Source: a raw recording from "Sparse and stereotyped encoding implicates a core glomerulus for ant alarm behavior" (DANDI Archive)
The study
The authors image odour-evoked calcium responses in the antennal lobe, the brain's first smell centre, of living clonal raider ants (Ooceraea biroi). They ask how alarm pheromones are represented across glomeruli and how alike this is between individuals.

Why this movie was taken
It is one of many recordings in which one alarm pheromone, general odorant or paraffin oil control is given; this ant belongs to the unilateral alarm pheromone set. A worker 97-104 days into adulthood received 48% 4-methyl-3-hexanol from 2.3 to 7.3 s. GCaMP6s in olfactory sensory neuron axons brightens as calcium rises. Right antennal lobe, two-photon; up is lateral and right anterior, though the picture may be rotated or mirrored. Left panel: fluorescence, dim planes brightened. Right panel: largest rise among planes over the first two volumes, black 0% or less to white +313%; falls are not shown. Each frame is a maximum projection of 8 of 33 planes (35-140 µm deep), so depth is lost; 40 volumes, about 1.2 s apart, 0 to 47.18 s. Pixels 0.385 µm. Sideways movement was corrected per plane; depth drift and bleaching were not. Movement or drift can cause speckle, patches or bright edges at right.

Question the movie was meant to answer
Does calcium in the sensory axons change around this odour pulse and, if so, where, when and for how long?

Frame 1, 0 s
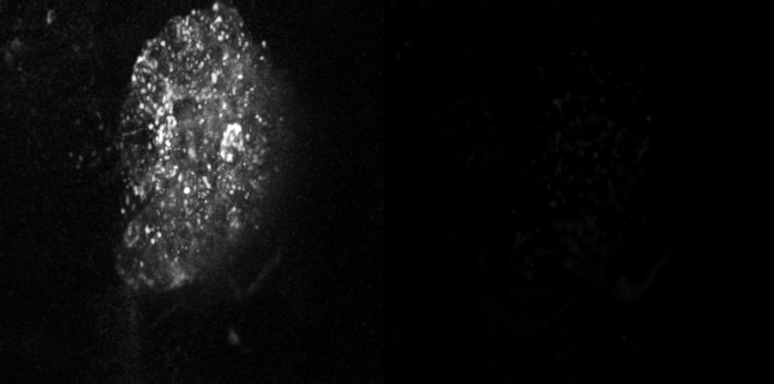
The antennal lobe is at rest, about two seconds before the odour arrives. Olfactory sensory neurons in the antenna send their axons into this lobe, where axons of neurons sharing a receptor generally converge on the same glomerulus, a ball of synapses. Ants have several hundred glomeruli. When an odorant opens receptor channels in the antenna, spikes travel down the axons and calcium enters the terminals, triggering transmitter release onto projection neurons and local interneurons. GCaMP6s in the axons reports that calcium, though it rises and decays more slowly than the spikes. The experiment asks which glomeruli 4-methyl-3-hexanol, an alarm pheromone, recruits and for how long.

The sensory axons fill an elongated, sharply bounded lobe with diffuse neuropil signal, many bright puncta and one especially bright ring-like cluster. The puncta are probably axonal swellings or indicator accumulations. Resting brightness also depends on indicator amount and axon density, so the cluster need not be the most active site. Individual glomeruli are hard to separate because eight depths are merged.

The change map is almost black, with only faint specks and edges and no glomerulus-sized rise. This volume helps define the baseline, so near-zero change is expected and cannot rule out steady spontaneous firing.

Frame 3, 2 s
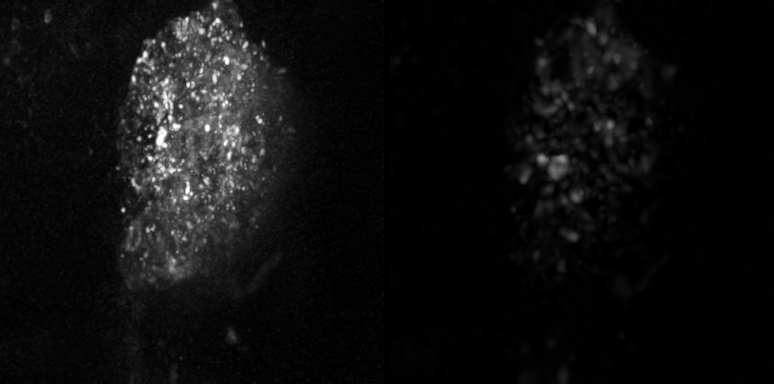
The antennal lobe has probably moved in depth just as the odour is due, so the sensory axons cannot yet be said to have responded. The ring-like cluster has broken up into fainter puncta, the dark gap beside it has filled in, and other bright spots have been replaced by new ones. Calcium entry brightens terminals where they lie but does not redraw their anatomy, whereas a shift brings different axons into each plane. The ant's muscles or haemolymph pumping could push the brain this way.

The change map now shows modest rises scattered through most of the lobe, and also a patch outside it, which favours movement. A few rounded patches, the strongest a cluster near mid-lobe, are about the size expected of glomeruli and could include early calcium entry. This volume begins around odour onset and takes about a second to scan, so a very early response is possible. Rises that hold their place and grow during the pulse would support one.

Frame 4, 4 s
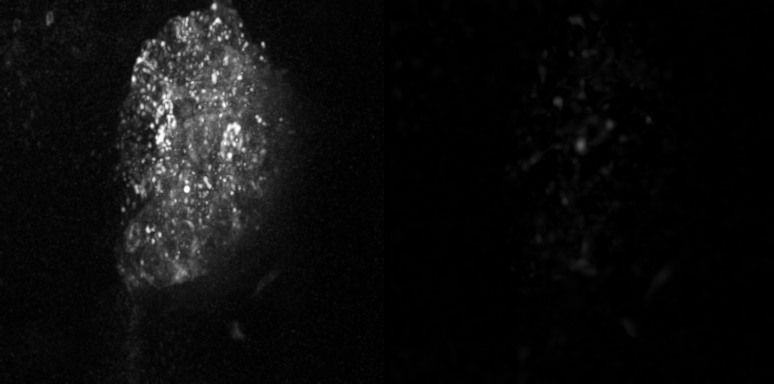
The antennal lobe has largely returned to its starting depth, and about two seconds into the pulse its sensory axons show no clear calcium response. The ring-like cluster is whole again and the dark gap beside it has reopened, so the same axons are back in the scanned planes.

Most of the scattered rises vanished with that return, including the strong mid-lobe cluster, which I had kept as possible early calcium entry. Terminals driven by an odour still being delivered should usually stay bright, and GCaMP6s decays too slowly for so complete a loss to be likely, so movement now explains that cluster better.

A few small spots remain near mid-lobe; one holds its earlier place but is dimmer, and the brightest is largely new. They could be weak local responses, but faint rises outside the lobe show that the tissue has not fully realigned. Reduced firing would be invisible in this map. A late or weak response remains possible.

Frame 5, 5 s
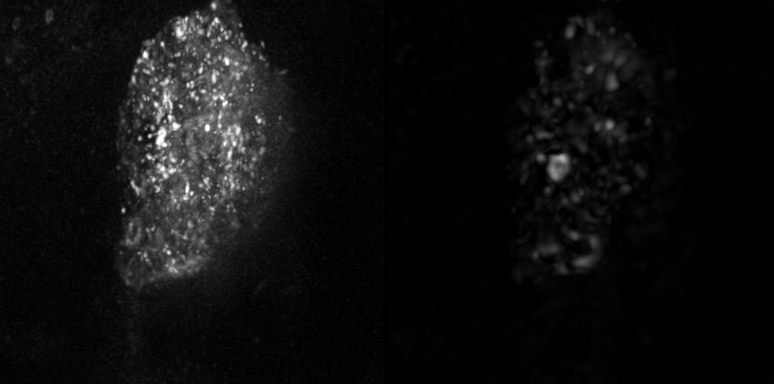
The antennal lobe has probably shifted back to nearly the depth it held at 2 s, and about three seconds into the pulse its sensory axons still show no convincing calcium response. The ring-like cluster is fragmented again, the dark gap beside it has filled in, and the puncta match those at 2 s better than those at 4 s, so different axons are being scanned.

A compact mid-lobe patch, about 7 µm across at half its height, dominates the change map, and calcium entering terminals that share a receptor could look like this. However, it has the same place and size as the strongest patch at 2 s and is only about a quarter brighter. A glomerulus carried into a plane that previously held dim tissue therefore explains it better than a new response.

Among the small earlier spots, the brightest has nearly gone, while another held its place and strengthened. Scattered rises and a curved one near the lobe's lower end fit displacement. A response lagging the nominal odour start remains possible: odour still has to reach the antenna, and in related recordings from this species calcium responses were typically not detected in the first five volumes (PMC11265976).

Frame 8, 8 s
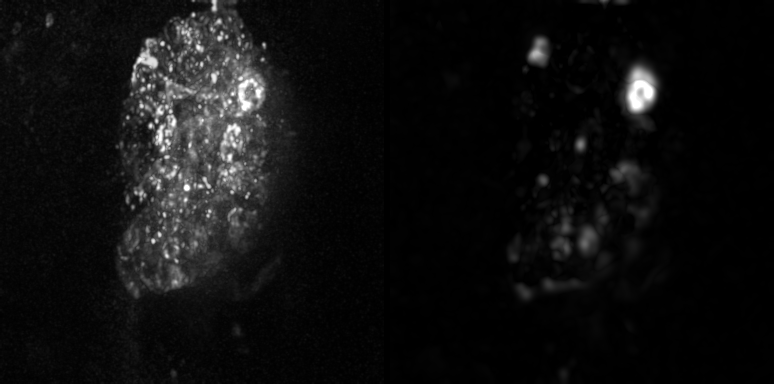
The sensory axons now respond, with calcium rising in several glomeruli. A small upper-left patch brightened at about 6 s and a broad patch at the upper right at about 7 s, while the lobe stayed at nearly its 5 s depth, so displacement is unlikely to explain these onsets. They lag the nominal odour start by about four to five seconds, perhaps mostly the time odour takes to reach the antenna.

As the lobe returns close to its starting depth, about a second after the pulse ends, the upper-right glomerulus stands out as a hollow ring roughly 17 by 11 µm, with rises at the top of the +313% scale. At nearly this depth about two seconds into the pulse, no such rise was seen. The hollow form fits terminals concentrated in a glomerular rim, as honeybee sensory axons branch mainly in the outer regions of glomeruli (PMC4148592).

The mid-lobe patch persisted to 7 s but vanished on return, which supports displacement. Weaker rises at the lobe's right edge and in rounded sites lower down were also absent at nearly this depth at 4 s, so they are probably weaker responses, although the slices do not match exactly.

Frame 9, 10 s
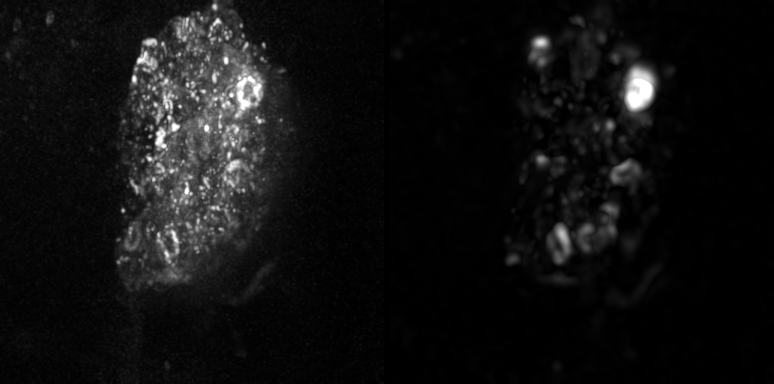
The main responding glomerulus keeps its calcium elevated about two and a half seconds after the pulse ends, and its signal has now survived a change of depth. The lobe has probably shifted again: the dark gap has refilled, the puncta are rearranged, and a strip of tissue outside the lobe shows a faint rise. The upper-right ring nevertheless holds its place at the top of the scale, which strengthens the case for calcium entry into its terminals. Slow GCaMP6s decay could explain part of this persistence, and lingering odour or continued firing the rest. Its hollow has nearly filled in the change map but remains in the fluorescence, so a different slice through the glomerulus may explain that. Because the map is at its ceiling, any further growth there would be hidden.

The upper-left patch also persists, though reshaped. The weaker rises at the right edge and lower in the lobe now resolve into glomerulus-sized rims. At nearly this depth at 2 and 5 s, these places were much dimmer, so weaker odour responses explain them better than displacement alone. The changed slice probably accounts for their new shapes.

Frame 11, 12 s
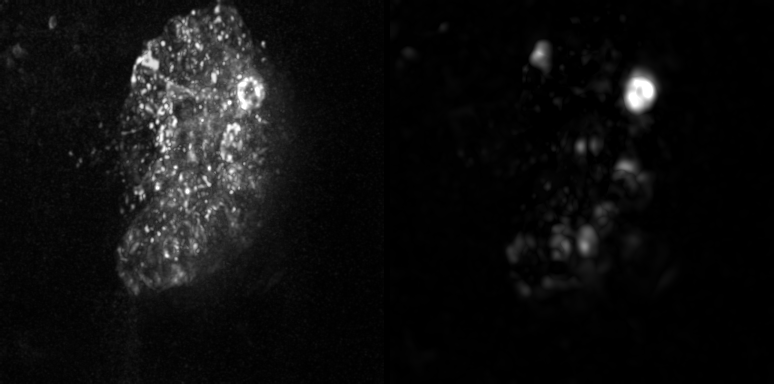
The main responding glomerulus keeps its terminals calcium-loaded nearly five seconds after the pulse ends, with little sign of recovery. As the lobe probably moves back toward its starting depth, the dark gap reopens and most of the fine scattered rises fade, yet the upper-right ring stays near the top of the scale. Its hollow shows again, supporting my view that the filling-in was a different slice through the same glomerulus. GCaMP6s decay alone may not explain so long a plateau. Continued firing, perhaps from odour lingering in the antenna, could contribute, although the ceiling could hide a partial decline.

The upper-left patch persists but has dimmed since 10 s, which could be early recovery or the changed slice. Lower in the lobe, the elongated rim has given way to a differently shaped patch while its neighbour is brighter, and the right-edge rise remains. All stay well above what was seen at nearly this depth at 4 s, which supports weaker responses there. Their changing shapes, with faint rises also outside the lobe, mean displacement still contributes to how bright each looks.

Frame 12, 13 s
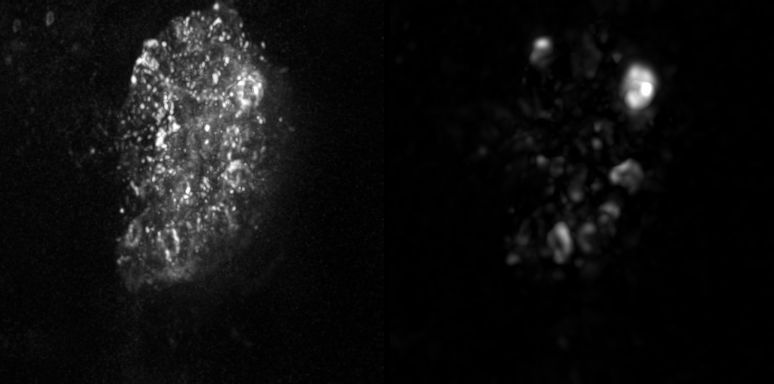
The main responding glomerulus still holds high calcium six seconds after the pulse ends, but its terminals may now be starting to recover. Most of its ring has fallen below the top of the scale, leaving one saturated spot on the side away from the lobe's centre. The lobe has probably shifted in depth again, as the dark gap has largely refilled and the puncta are rearranged, so a different slice could explain this. However, the glomerulus stayed brighter during the similar shift at 10 s, which makes some real decline plausible: calcium being cleared as firing wanes, reported late by GCaMP6s.

The upper-left patch has brightened at its tip, so its dimming at 12 s was not clearly recovery. Lower in the lobe, the elongated rim has returned with the shift and matches a ring in the fluorescence, while its neighbour has dimmed. The slice therefore decides which of these glomeruli looks brighter. Calcium is probably raised in the elongated one all the same, because its place was much dimmer at a similar depth at 2 s. The right-edge rim persists too.

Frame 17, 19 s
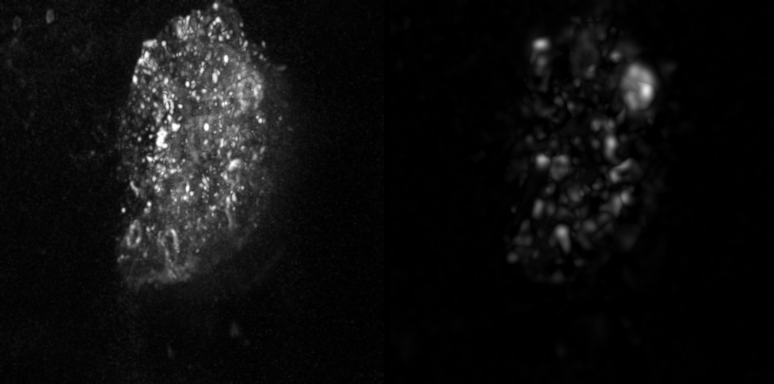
The main responding glomerulus is now slowly recovering, although its terminals still hold raised calcium about twelve seconds after the pulse ends. The saturated spot persisted to about 17 s, then faded below the ceiling, and the rest of its rim is greyer too. The lobe came nearer its starting depth around 16-17 s and has since shifted away. The glomerulus is nonetheless dimmer than in the comparably displaced lobe at about 15 s, which supports the decline suspected at 13 s. So gradual a fall probably reflects waning firing and calcium clearance, with some bleaching possible; lingering odour could be prolonging it.

The upper-left site keeps a bright but less intense tip. Lower in the lobe, the elongated rim survived to 17 s before being reshaped, and the right-edge rim has persisted. Both remain brighter than at a similar depth at 2 s, so weaker responses probably continue there, although drift could add to them. The mid-lobe patch appeared at 15 s, vanished, and is back now with many scattered rises and an elongated bright spot to its right that grew from about 18 s. Neither place was raised at 8 or 12 s, near the starting depth, so displacement explains both better.

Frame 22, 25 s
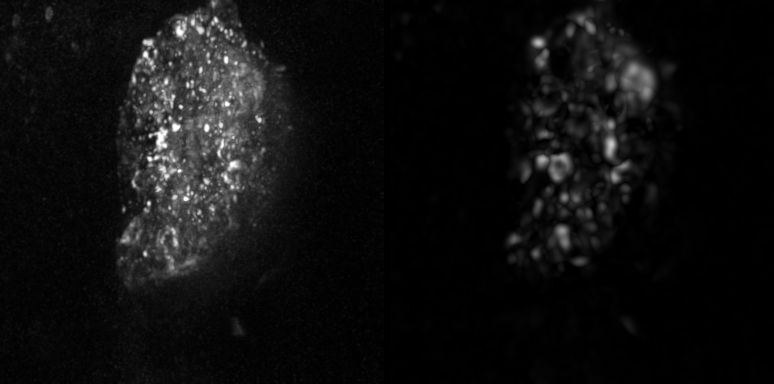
The main responding glomerulus keeps recovering, its terminals still holding some raised calcium about 18 seconds after the pulse ends. Its brightest spot faded stepwise and the whole patch is now a more even mid-grey, still in place. The lobe stayed displaced throughout, its puncta changing only gradually, so a fall this steady is better explained by calcium clearance and waning firing than by a jump to another slice, although slow drift or bleaching may add to it. The long tail outlasts what GCaMP6s decay alone would probably give, so residual firing or lingering odour remains plausible.

The mid-lobe patch did the opposite, strengthening into a clear ring-shaped rim while the responder dimmed. With a rise also appearing in tissue outside the lobe, this fits a glomerulus drifting into the scanned planes rather than a late response. The upper-left site remains bright with little net recovery, so drift may now be adding to its signal. The curved rim at the right edge has shrunk without clearly dimming, so its remaining brightness is probably part response and part displacement.

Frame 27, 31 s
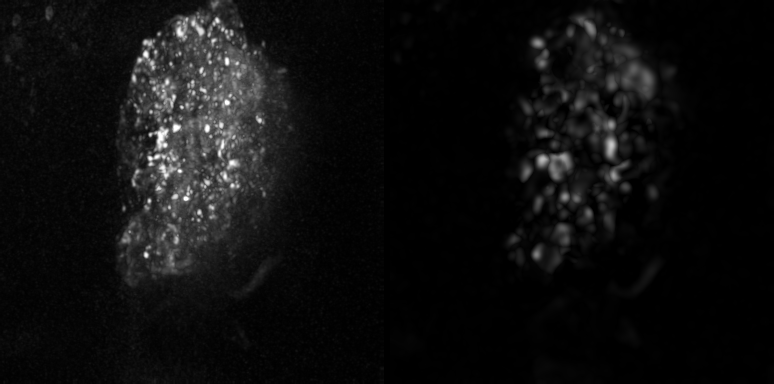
The responding glomerulus continues its slow recovery: about 24 seconds after the pulse, its terminals show only a modest calcium rise. The patch dims gradually in place, its rim still faintly visible. Over the same interval the mid-lobe ring and the elongated spot to its right stay almost as bright, and are now stronger than the responder. General bleaching should have lowered these too, so the selective fall better fits calcium clearance as firing wanes, although slow drift could still contribute locally.

The steadiness of those other sites fits glomeruli and puncta held in displaced planes, rather than a response decaying after the odour. A rounded patch at the lobe's lower end strengthens at about 30-31 s, while a curved strip outside the lobe becomes clear in both panels; continued tissue movement probably explains both. The upper-left site has now dimmed somewhat, so it may be recovering late, but its origin remains less certain than the main responder's.

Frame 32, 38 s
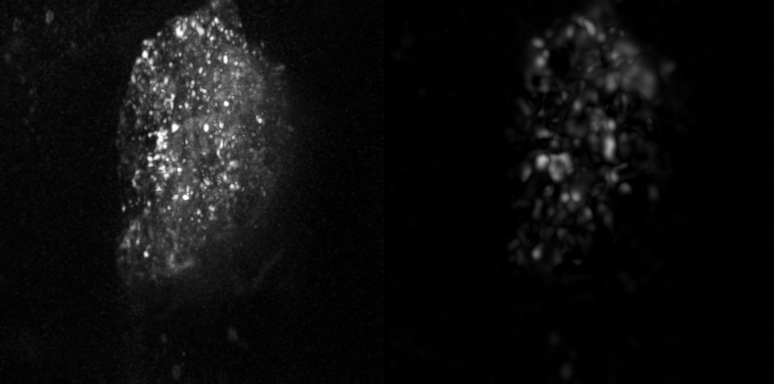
The main responding glomerulus is still recovering, but more slowly: about 30 seconds after the pulse, its terminals keep a faint calcium rise that has dropped by about a quarter since 31 s. The patch and its blurred rim stay in place, fading in small steps. Calcium clearance nearing its end, perhaps with a little residual firing, would slow in this way. However, a displaced slice through this glomerulus could also leave a constant offset from baseline, so the remaining signal need not all be calcium.

The lobe stays displaced and makes small movements. The rounded patch at the lower end broke up within a few seconds, and the strip outside the lobe faded and weakly returned, supporting movement as the cause of both. The mid-lobe ring and elongated spot held steady to about 36 s and are only slightly dimmer now, unlike a decaying odour response. The upper-left site is dimmer but changes shape from volume to volume, so its recovery remains uncertain. No new site responds convincingly.

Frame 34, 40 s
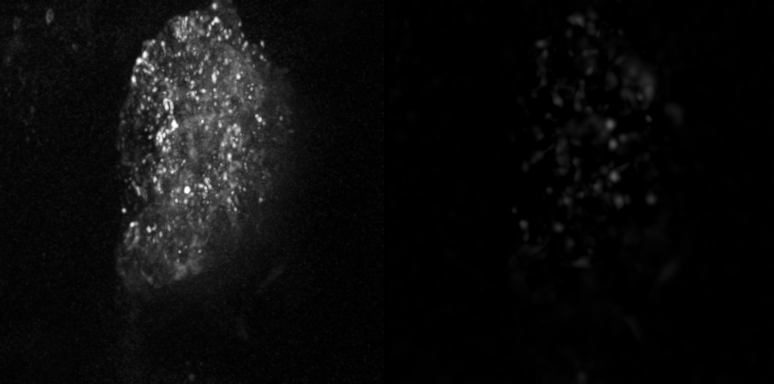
The lobe swings back toward its starting depth within about one volume, and the sensory axons of the main responding glomerulus still carry a faint calcium rise some 32 seconds after the pulse. A looped bright cluster re-forms near the left edge while the puncta rearrange. At the same moment the mid-lobe ring and elongated spot, still strong at 39 s, all but vanish. Calcium clearance and GCaMP6s decay should not empty several sites together so abruptly, so displacement best explains their long persistence.

The upper-right responder keeps its place as a dim patch with a faint rim. This makes the constant displaced-slice offset I raised at 38 s less likely to explain all its remaining signal, and supports slow, nearly complete recovery. Faint rises outside the lobe show that realignment is incomplete, so some offset may remain.

The upper-left, right-edge and lower sites are reduced to weak specks. Near this depth they were raised at 8 and 12 s but hardly at 4 s, so their early rises were probably responses that have since recovered. Much of the upper-left site's late brightness was displacement.

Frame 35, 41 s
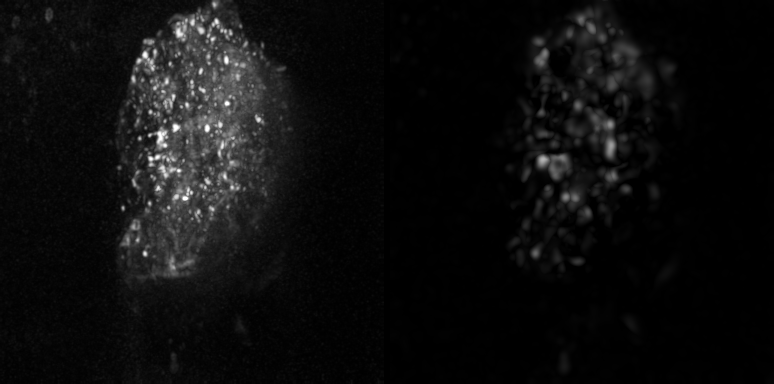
The lobe swings away from its starting depth again within about one volume, so the sensory axons have not started a new response. The looped cluster has broken up, the dark gap beside it has filled in and the puncta are rearranged. Rises reappear through the lobe at once, including a mid-lobe ring with a bright spot beside it, the elongated spot to its right and a patch at the upper-left site. These sites faded together at 40 s and now return together, with no odour given since 7.3 s. Displacement explains that better than calcium, which would have to switch off and on in unrelated glomeruli within about two seconds.

The responding glomerulus does not rebound with them. Its terminals keep only a faint, blurred rise about 34 seconds after the pulse, little changed across the shift, which supports a nearly complete recovery. A dim curved band just above it is newly visible and probably comes from displaced neighbouring tissue.

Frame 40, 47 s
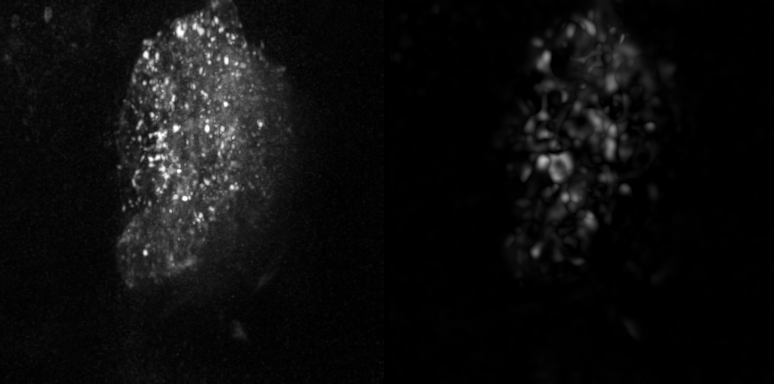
The sensory axons show no new response as the recording ends, about 40 seconds after the pulse, and the main responder stays close to recovery. Its terminals keep only a faint, blurred rise at the upper right, with no rebound, so calcium clearance is probably almost finished. A small persistent offset from displaced planes or slight residual firing cannot be excluded.

The lobe is still moving. The mid-lobe ring stayed clear to 45 s, nearly vanished at 46 s as the puncta rearranged, and returned within one volume. The upper-left site dimmed and recovered with it, whereas the elongated spot stayed almost as bright, so this shift probably brought in different planes from those at 40 s. Such rapid reversals again favour displacement over calcium.

Overall, calcium rose from about 6-7 s, very strongly in one upper-right glomerulus and probably more weakly at upper-left, right-edge and lower sites. The main responder fell to half its displayed peak by about 22 s and faded over roughly 30 seconds. Late brightness elsewhere is mostly displacement, and falling responses cannot be judged here.

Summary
Olfactory sensory neurons in the antenna carry odour-evoked spikes along their axons into the antennal lobe. Axons of neurons sharing a receptor generally converge on one glomerulus, where calcium entry drives transmitter release and brightens GCaMP6s. The lobe was at rest at 0 s. From 2 s it shifted repeatedly in depth, and the puncta rearranged each time.

At 4 s, near the starting depth, no clear response was visible. A small upper-left site rose at about 6 s and an upper-right glomerulus at about 7 s, while the lobe held one displaced depth. By 8 s the upper-right glomerulus was a strong hollow ring, and weaker rises had appeared at the right edge and lower in the lobe. The main responder stayed near the top of the scale to about 12 s, fell to half its displayed peak by about 22 s and was faint from 38 to 47 s. Mid-lobe and elongated sites strengthened late and vanished and returned together around 40 s, so they probably reflect displacement.

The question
Largely answered. Calcium rises convincingly in the sensory axons of one upper-right glomerulus, perhaps anterolateral if the stated orientation holds. The 4 and 8 s frames, at similar depth, show the change. The 13 s frame shows it surviving a shift, and 38 and 47 s show near recovery in place. Upper-left, right-edge and lower sites probably respond more weakly: they were raised at 8 and 12 s, but not at nearly the same depth at 4 s, and had largely fallen by 40 s. The same sites brightened, most of them less strongly, in a repeat 48% trial and a 3% trial of this ant. A few responding glomeruli among about 500 fits the sparse alarm pheromone coding reported for this species (PMC11265976). Onset comes about four to five seconds after the nominal odour start, as in those two trials; odour travel time may explain much of this. The main response outlasts the pulse by roughly 30 seconds, and the scale's ceiling hides its peak. Late signals at weaker sites cannot be separated from movement, and decreases are not displayed. Without a paraffin oil control to compare, odour specificity is not proved.

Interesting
1. The main responder's calcium declines over tens of seconds. Single-spike GCaMP6s signals in mouse sensory neurons decay with a time constant near 0.7 s (PMC5898788), so the indicator alone is an unlikely cause. Axons may keep firing, or odour may linger. I am fairly sure of the slow decline, since two more trials of this ant also took roughly ten seconds to halve from peak, but unsure of its cause. Varying pulse length while measuring odour at the antenna and recording sensory spikes would separate these.

2. The rise is strongest in a rim around a darker centre at 8 s. Sensory terminals may occupy the glomerular shell, as in honeybees (PMC4148592), leaving the core to other neurites. I am moderately sure, because the hollow also shows in fluorescence, although the slice changes. Single-plane stacks with sensory axons and projection neurons labelled separately would test it.

3. The lobe shifts around odour onset and again long afterwards. An alarm-related motor reaction could cause the first shift, but this ant's two other trials lacked so large a shift at onset, and later shifts here came without odour. Spontaneous muscle or haemolymph pumping is therefore more likely. My confidence is low. Filming the body, adding a calcium-insensitive marker and comparing shift times across odour, oil and no-stimulus trials would test it.

